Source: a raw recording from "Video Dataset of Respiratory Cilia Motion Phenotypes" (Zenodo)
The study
The authors filmed cilia on pieces of mouse trachea with a high-speed camera, untreated or under different temperatures, drugs or ACE2 manipulation, to build a benchmark set for computer analysis of ciliary motion.

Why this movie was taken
It is one of 14 control recordings, one field among several from what the file names suggest is the first of two preparations (inferred); the number of mice is unknown. The sample is a live tracheal explant (ciliated airway epithelium) from BALB/c mice aged 6-10 weeks, in L-15 medium with 10% FBS, imaged within 2 days of collection at 22 C, with the ciliated edge seen from the side. Grey is label-free DIC, a single focal plane; there is no fluorescent marker. The field is 64 µm wide (0.0998 µm per pixel). There are 125 frames, 8 ms apart, 0 to 0.992 s, the whole deposited clip from a 6 s recording; timing rests on the stated 250 frames/s. Pairs of raw frames were averaged, which blurs very fast motion; camera stripes were subtracted, the image shrunk, and no registration applied. Small motionless dark specks are probably dust in the optics. No stimulus is recorded; the direction of the larynx is unknown.

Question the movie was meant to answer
How, if at all, do the cilia along this untreated edge move at room temperature, and how fast and regularly?

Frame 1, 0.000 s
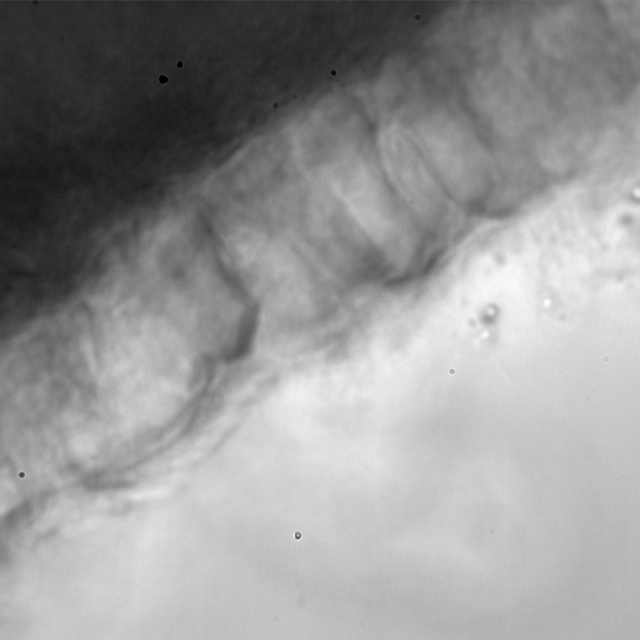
This is the cut edge of a living mouse tracheal lining, an epithelium in which multiciliated cells stand among secretory, mostly club, cells, with basal cells beneath. The columnar cells lie side by side, their lateral borders showing as oblique lines running from the dense underlying tissue to the lumenal surface, where several apices bulge as domes into the medium. Without a marker, I cannot say which domes are secretory.

From other work, each multiciliated cell carries a few hundred cilia several micrometres long. Axonemal dynein, burning ATP, slides the microtubule doublets to bend each cilium through a power stroke and a recovery stroke, and neighbouring cilia coordinate through the fluid to move mucus. Cooling to 22 °C slows this cycle well below its rate at body temperature. The recording asks how fast and regularly this untreated edge beats.

At this instant, fine strands leave the apical surface and lean along it, clearest beside the large bulging cell, and a hazier fringe continues along the rest of the edge. These are probably cilia in bundles, caught at some phase of the stroke or resting. Small particles in the nearby medium, perhaps shed material or mucus, could report flow. One frame cannot show whether anything is beating.

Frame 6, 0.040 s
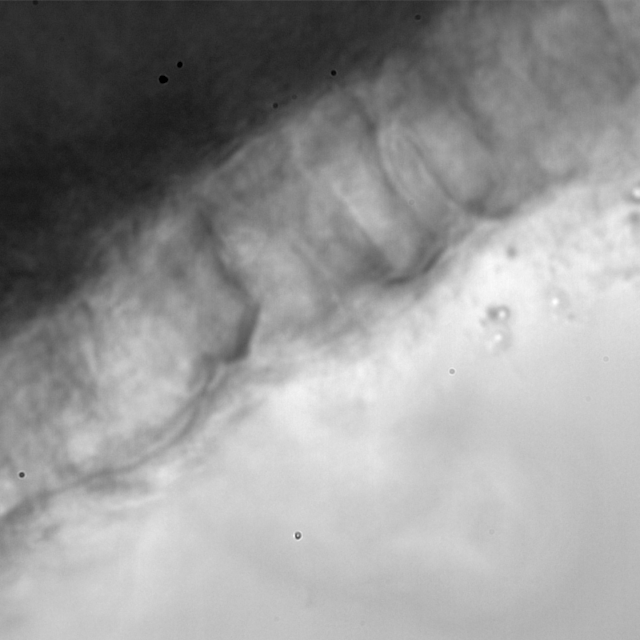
The cilia are moving: within 40 ms the fringe between the large bulging cell and the next dome rearranges from frame to frame, while the lateral cell borders behind it stay put, so the tissue itself is not shifting. Along the bulging cell, the outer strands fade and regroup, leaving its apical outline clearer with a separate bundle lying just off it. This supports the earlier reading of these strands as cilia, probably bending under dynein-driven sliding. The interval is probably only part of one cycle, so neither rate nor power-stroke direction can be read yet.

The particles in the medium, which lie beyond the next dome, travel along the epithelium away from the bulging cell. The one closest to the surface goes farthest, about 1.4 µm, yet it hardly moves for the first 0.016 s and then accelerates to roughly 65 µm/s; those farther out cover about 0.7-1.2 µm. The larger cluster changes appearance, perhaps tumbling in shear or shifting focus. A start this abrupt fits flow driven by local cilia better than steady background drift, which is still not excluded.

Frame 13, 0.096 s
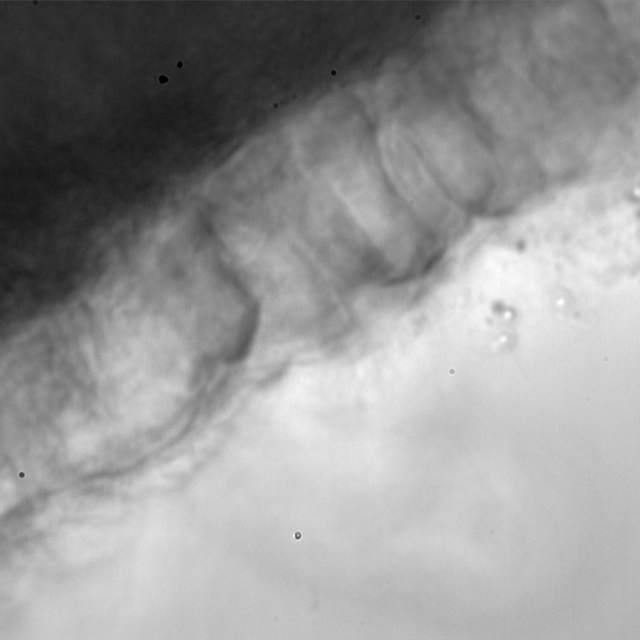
The cilia go on reshaping their arrays, and the flow they probably drive slackens. By about 0.064 s, strands beside the shoulder of the large bulging cell gather into a distinct bundle, which then stays in nearly the same place. Beyond it, the haze over the neighbouring cell thins until the apical outline shows, while cilia along the bulging cell spread farther into the medium. These arrays are probably bending and regrouping through part of a stroke, with a slower phase or brief hold near the shoulder; cilia leaving the focal plane could also account for some of the clearing.

The particles keep their direction but average only about 10-20 µm/s, and the one nearest the epithelium covers most of its distance before 0.064 s. That unevenness fits pulsed ciliary pumping better than constant drift alone. The fringe has not returned to its 0.040 s arrangement, so no full beat is established, and stroke direction remains uncertain.

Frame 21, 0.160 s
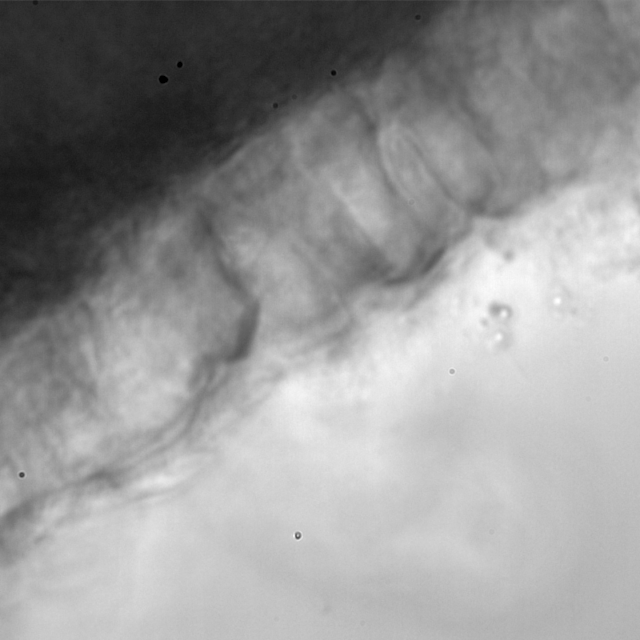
The cilia now appear to be swinging back, and the nearby fluid reverses with them. Along the large bulging cell, outer cilia first hold together as one long bundle reaching past its shoulder, sharpest at about 0.120-0.136 s. By 0.160 s that bundle has loosened into fine, divergent strands, and strands again blur the neighbouring cell's apex. Cilia that had lingered together near the end of a swing are probably leaving it at slightly different times, although movement out of the focal plane could look similar.

The particles stall near 0.10 s, then head toward the bulging cell. The one nearest the epithelium returns about 1.5 µm, mostly after 0.120 s, whereas those farther out move only about 0.3-0.6 µm. Reversal that weakens away from the surface argues for ciliary driving over constant drift, and corrects my earlier suggestion of one-way pulsed pumping: net transport is not established. With only one turnaround visible, neither beat period nor power-stroke direction is settled.

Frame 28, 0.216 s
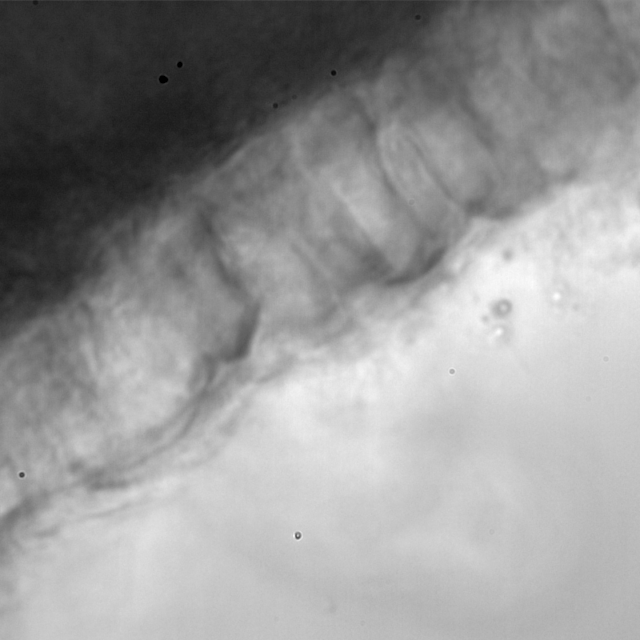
The cilia finish their first return swing and start a second push within this interval. The particle nearest the epithelium keeps moving toward the large bulging cell, by almost another 1 µm, until about 0.196 s. It then turns within roughly 10 ms and by 0.216 s has come back about 0.9 µm, at up to 60 µm/s. It therefore ends almost where it began only because two opposite swings fall in the same interval. The first return totals about 2.5 µm, equal to the first push. The outer particles turn slightly earlier, shift only about 0.1-0.4 µm along the edge and drift toward the surface, so the oscillation is still strongest near the cilia.

Along the large bulging cell, the loosened strands of 0.160 s first form a diffuse haze against its shoulder. From about 0.200 s some gather into a fine outer band, which by 0.216 s is separated from the inner strands by a clear gap. The inner strands keep much the same course throughout, so these cilia are probably at different phases or depths rather than swinging as one sheet.

The first full cycle of flow, from turn to turn, lasts roughly 0.18-0.19 s. One cycle says nothing about regularity, and the power stroke is unassigned.

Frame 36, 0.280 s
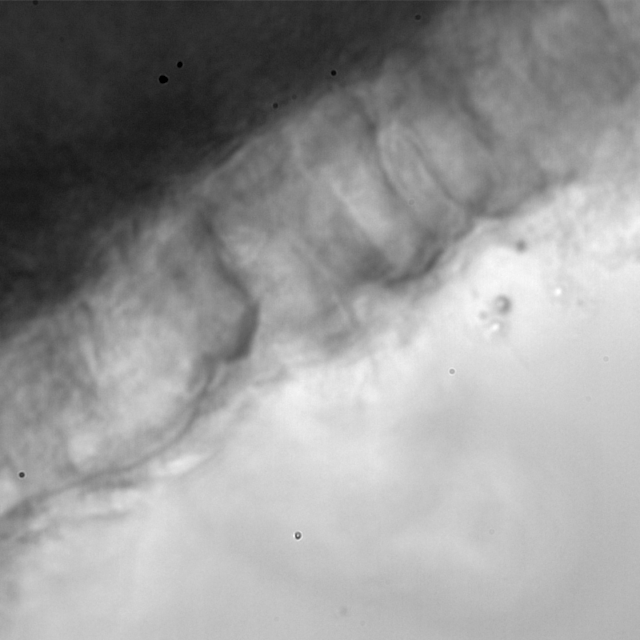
The cilia carry through a second push of fluid away from the large bulging cell, so the back-and-forth is repeating. The particle nearest the epithelium advances another 1.6 µm, nearly all by 0.248 s (roughly 50 µm/s), then stops near 0.27 s. Counted from its turn at 0.196 s, the push covers about 2.6 µm, almost the same as the first. Those farther out shift only about 0.4-0.6 µm, mainly toward the surface, so the push still fades away from the cilia. The slower inward shift could be recirculation or drift.

During this push, the outer cilia along the bulging cell stand apart from the inner strands as a long, smooth bundle, clearest at about 0.256 s. The gap then shortens to a small patch by 0.280 s, while the inner strands tighten against the apex. The outer cilia have probably swept through part of a stroke and begun to regroup, or partly left focus.

The two outward swings of the particle peak about 0.17 s apart, suggesting close to 6 Hz where it lies. One repeat cannot establish regularity, nor identify the power stroke.

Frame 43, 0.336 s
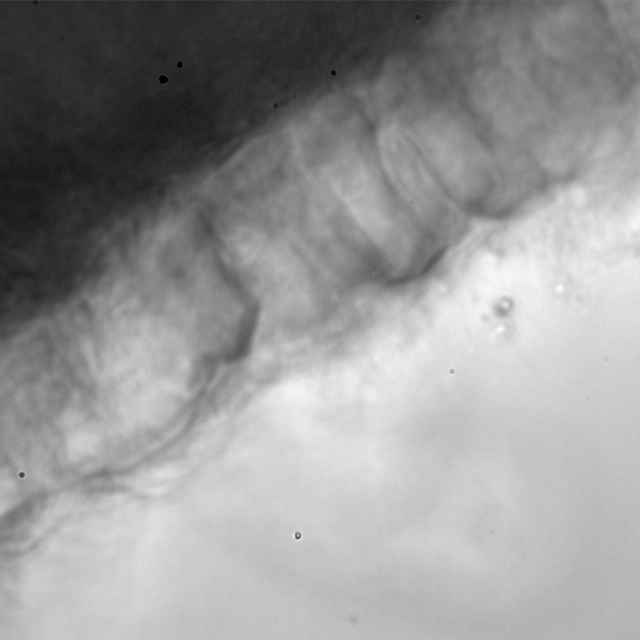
The cilia make a second return swing. The particle nearest the epithelium travels about 2.1 µm back toward the large bulging cell, slowly until 0.304 s and fastest between about 0.312 and 0.328 s (roughly 50 µm/s). It blurs on the way, probably by shifting in depth, but can still be followed. The outer particles shift only about 0.2-0.4 µm and do not clearly reverse with it, so the strong oscillation remains confined near the cilia.

On the neighbouring cell, strands thicken into a tuft over the apex, densest near 0.304 s as it was near 0.136 s. Along the bulging cell, outer cilia draw into a long bundle reaching past the shoulder by about 0.296-0.304 s, then spread into finer strands, while the inner strands still hug the apex. That recalls the earlier bundle, but strands here also regrouped in between, so this cell need not keep the same interval. Some of its cilia may also be changing depth.

The neighbouring tuft and the backflow both recur after roughly 0.17 s, supporting a beat near 6 Hz at those sites. Two cycles still say little about regularity, and the power stroke remains unassigned.

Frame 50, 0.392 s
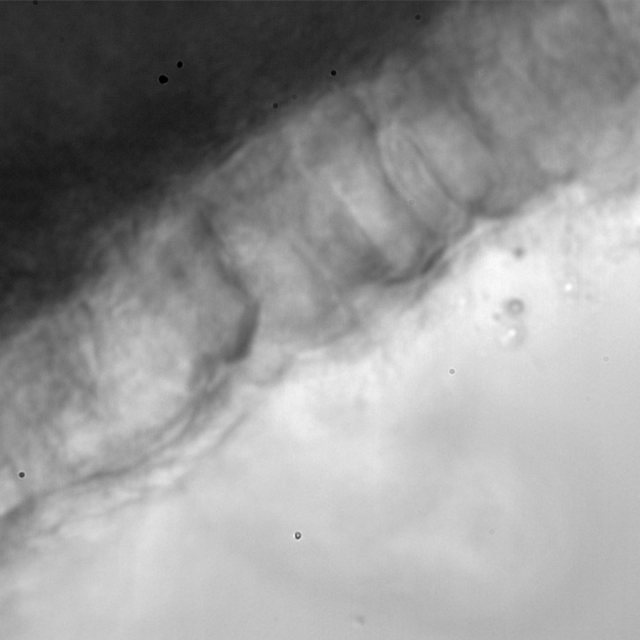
The cilia drive a third push of fluid away from the large bulging cell, and this one reaches farther out. The particle nearest the epithelium ends its return at about 0.352 s, sharpens again, and covers about 1.9 µm along the surface by 0.392 s (up to 60 µm/s). The outer particles move about 0.8-1 µm the same way. They start slightly sooner and do most of it by 0.376 s, then slow while the nearer one continues. Near-surface cilia remain the likely source, although background flow may contribute.

Meanwhile, cilia along the bulging cell separate again into inner strands and an outer bundle, a small rounded bundle forms beside its shoulder much as at 0.064-0.096 s, and the haze over the neighbouring apex clears. On the next dome, cilia gather into distinct strands along its far side. They last stood gathered like this at about 0.06-0.18 s, roughly 0.3 s ago, and were spread during the push in between. The dome's cilia are therefore probably beating more slowly than the flow beside them, rather than joining every push.

The third push supports flow near 6 Hz beyond the dome, but it is not clearly finished, so regularity and power-stroke direction remain open.

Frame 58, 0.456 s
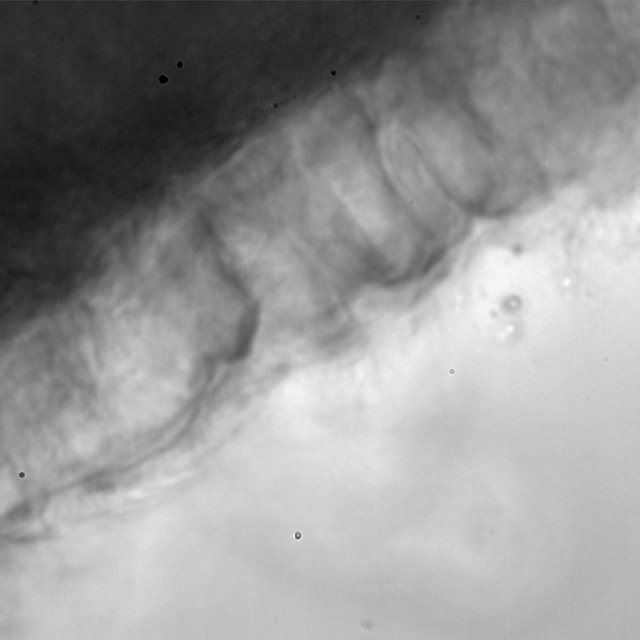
The cilia finish their third push and the fluid begins to turn back. The particle nearest the epithelium advances until about 0.424 s, completing a push of about 2.3 µm, then slips roughly 0.4 µm toward the large bulging cell by 0.456 s, so backflow has just begun. This push ends about 0.16 s after the second, keeping the flow near 6 Hz. The outer particles stop advancing near 0.42-0.44 s and shift about 0.5 µm toward the surface, while a blurred one far out in the medium moves about 1 µm away. That could be recirculation or flow unrelated to the cilia.

On the large bulging cell, the small rounded bundle beside the shoulder persists to 0.400 s, then flattens quickly by 0.416 s. It lengthens more gradually into a bundle reaching along the neighbouring cell by 0.448-0.456 s, while strands cloud that cell's apex again. The inner cilia tighten into smooth parallel strands against the apex, and a fine outer band forms again by 0.448 s, so cilia on this one cell probably remain at different phases or depths.

The neighbouring tuft is thickening again about 0.16 s after its last peak, in step with the flow.

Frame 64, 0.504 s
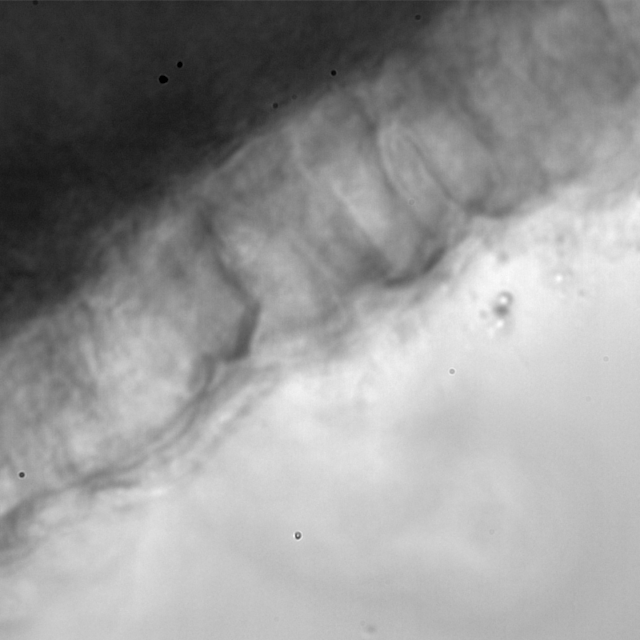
The cilia make their third return swing, and the backflow strengthens. The particle nearest the epithelium returns toward the large bulging cell by about 1.6 µm, mostly between 0.472 and 0.496 s (roughly 40 µm/s). The outer particles follow by about 0.8-1 µm, farther than in the earlier returns. A blurred particle far out continues away from the tissue, arguing against the whole medium sliding. As this happens, the smooth strand along the next dome's far side breaks into finer, spread strands, so its cilia may be adding their swing to the outer flow.

On the bulging cell, the long bundle at the shoulder loosens into several fine, divergent strands by 0.488-0.504 s.

Half a second in, the cells are keeping different time. The fringe over the neighbouring cell repeats about every 0.17 s (6 Hz), as does the nearest particle. Strands on the shoulder side of the bulging cell repeat about every 0.136 s (7 Hz), those farther from the shoulder about every 0.26 s (4 Hz), and the dome's about every 0.3 s (3 Hz). The beat is therefore locally regular without one rate for the edge. With strong flow both ways, the power stroke remains unassigned.

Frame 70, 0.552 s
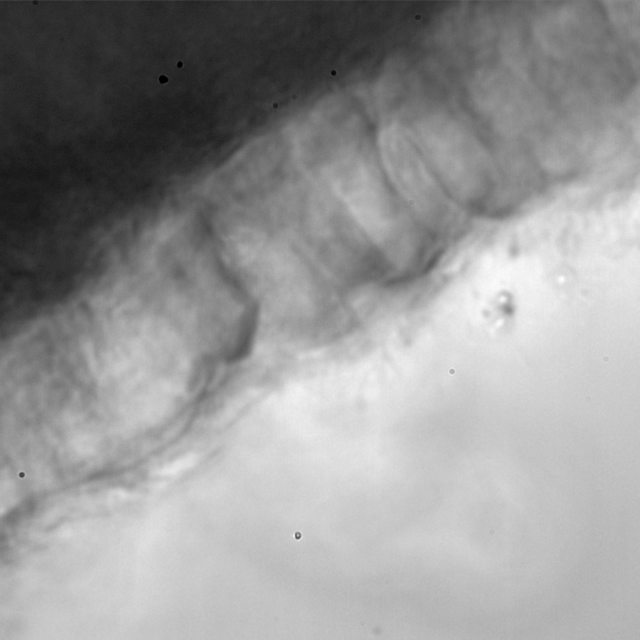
The cilia complete the third return swing and enter a fourth push away from the large bulging cell, weaker in the outer fluid than the third. The particle nearest the epithelium turns at about 0.520 s and then advances about 1.4 µm, at up to 65 µm/s, while the outer particles shift only about 0.3-0.5 µm. The push therefore again fades away from the surface, as the second did. The blurred particle far out keeps drifting its own way, probably in separate background flow.

On the bulging cell, the spread strands regroup by about 0.528 s into a fine outer bundle, separated by a clear gap from inner strands that barely change course. By 0.544-0.552 s the gap has shortened to a small patch. The haze over the neighbouring apex thins, as in each earlier push. The next dome is in a different state from the third push: its far-side cilia stand spread off the surface, much as at about 0.20-0.23 s, some 0.32 s earlier. That fits its slower beat near 3 Hz and may explain why the outer fluid gets less help this time.

The flow turned about 0.17 s after its previous turn, consistent with about 6 Hz. The power stroke remains unassigned.

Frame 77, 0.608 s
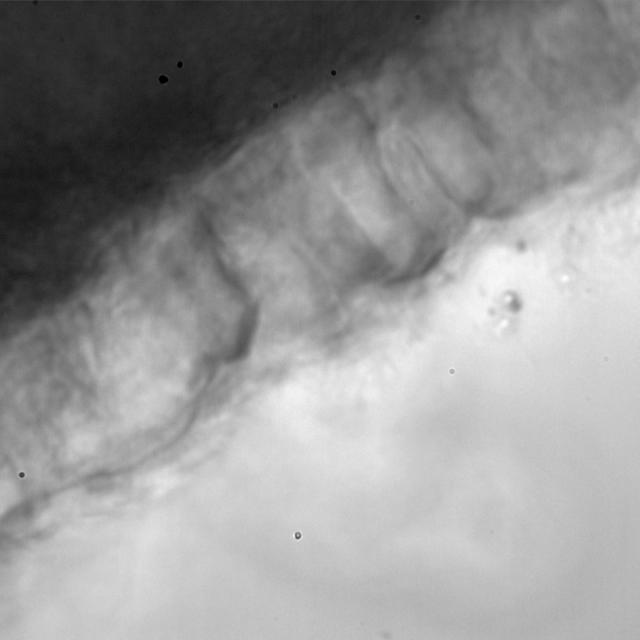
The cilia complete their fourth push and regroup, with no clear backflow yet. The particle nearest the epithelium moves about 0.9 µm farther from the large bulging cell and has nearly stopped by about 0.592 s. The whole push thus covers about 2.4 µm, much like the earlier three. The outer particles end about 0.4-0.8 µm farther on and keep creeping after the nearer one stops. Inertia is negligible at this scale, so lingering cilia elsewhere or background flow probably carries them.

On the bulging cell, a fine outer band stays separate to about 0.576 s, then the gap shrinks and blurs while the inner strands merge into a smoother line against the apex. Beside its shoulder, cilia gather into a compact bundle by 0.592-0.600 s that flattens and lengthens by 0.608 s, and strands cloud the neighbouring apex. These cilia are probably converging near the end of their swing.

The push ends about 0.17 s after the third, again near 6 Hz. The shoulder bundle last flattened 0.19-0.20 s ago, so it is not locked to the flow, as expected if that part of the cell beats faster.

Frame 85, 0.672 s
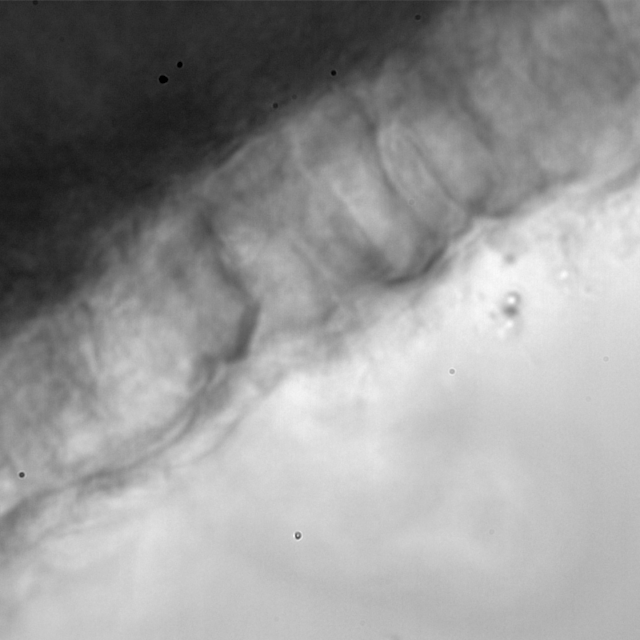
The cilia make their fourth return swing, and backflow follows. The particle nearest the epithelium moves only about 0.5 µm toward the large bulging cell by 0.640 s, then faster, at up to about 40 µm/s, for a total of roughly 1.6 µm. This is slower than its pushes, which peak above 60 µm/s. The outer cluster mainly tumbles, shifting less than about 0.7 µm, and the other outer particles barely reverse, so this return again fades away from the surface.

Beside the shoulder, cilia converge into a long, straight bundle by 0.632-0.640 s. A lens-shaped gap then opens between it and the inner strands, and by 0.672 s the bundle thins into finer strands. Its cilia are probably peeling away from the end of their swing, somewhat out of step with those beneath, though depth changes could contribute. The neighbouring tuft is densest near 0.640 s, once more just after the flow turns. Beyond the particles, a thick dark strand sharpens along the surface, perhaps a ciliary bundle or mucus coming into focus.

The four returns pass their midpoints near 0.15, 0.32, 0.48 and 0.66 s, about 0.17 s apart, so flow near 6 Hz is fairly regular here. The power stroke remains unassigned.

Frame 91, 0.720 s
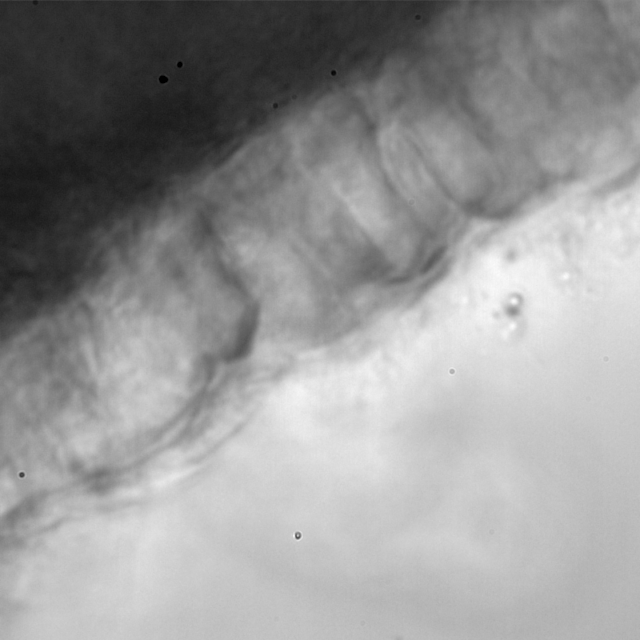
The cilia finish their fourth return swing and then start a fifth push abruptly. The particle nearest the epithelium slides another 0.7 µm toward the large bulging cell until about 0.704 s, then reverses and covers about 0.9 µm in the next 16 ms, reaching roughly 80 µm/s, the fastest push yet. The small net shift hides both swings. The outer particles move only about 0.1-0.3 µm, so the new push has hardly reached them.

Along the bulging cell, the peeled strands of 0.672 s blur into haze until about 0.696 s. They then gather quickly into a fine, smooth outer band that by 0.712-0.720 s is separated by a long bright gap from inner strands holding nearly the same course. The haze over the neighbouring cell thins until its apical outline shows, as it does in every push. Strands also gather again along the next dome's far side, about 0.3 s after they did near 0.39 s. That cell therefore joins this push as it joined the third, but not the second or fourth, which fits its slower beat.

The flow turned about 0.18 s after its previous turn, slightly longer than the cycle before, so the rate stays near 6 Hz. The power stroke remains unassigned.

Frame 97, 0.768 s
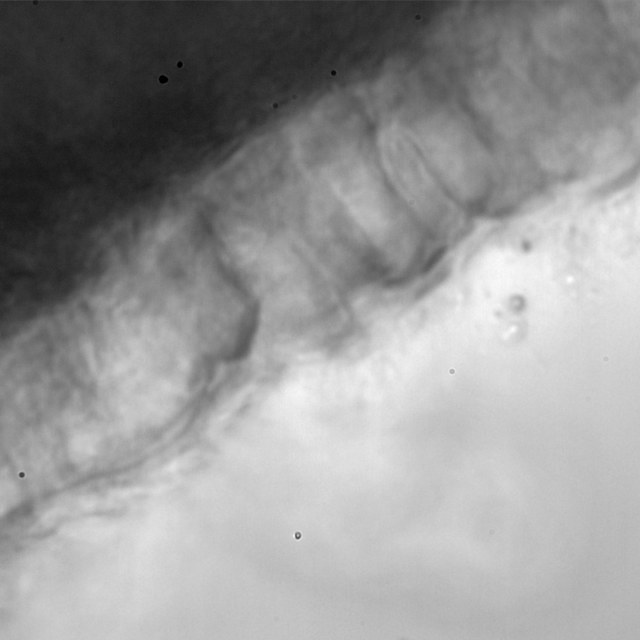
The cilia carry through the fifth push away from the large bulging cell, again mostly near the surface. The particle nearest the epithelium advances about 1.8 µm, fastest before about 0.736 s (roughly 55-80 µm/s), then slows almost to a stop. The whole push covers about 2.7 µm, only slightly more than the 2.3-2.6 µm of the earlier four. The outer particles shift about 0.3-0.8 µm.

As the push runs, the smooth outer band on the bulging cell fades by 0.744 s and breaks into short, blurred strands, while the inner cilia keep their course against the apex. By 0.768 s only a short bundle stands off near the shoulder. The outer cilia have probably swept on at slightly different times, or tilted out of focus. On the neighbouring cell, a step and a sharp border line emerge where it meets the next dome, probably exposed as cilia move aside rather than the cell changing shape so fast. The dome's own far-side cilia stay gathered in one smooth strand throughout.

The push ends about 0.17 s after the fourth, so flow near 6 Hz continues with similar strokes. The power stroke remains unassigned.

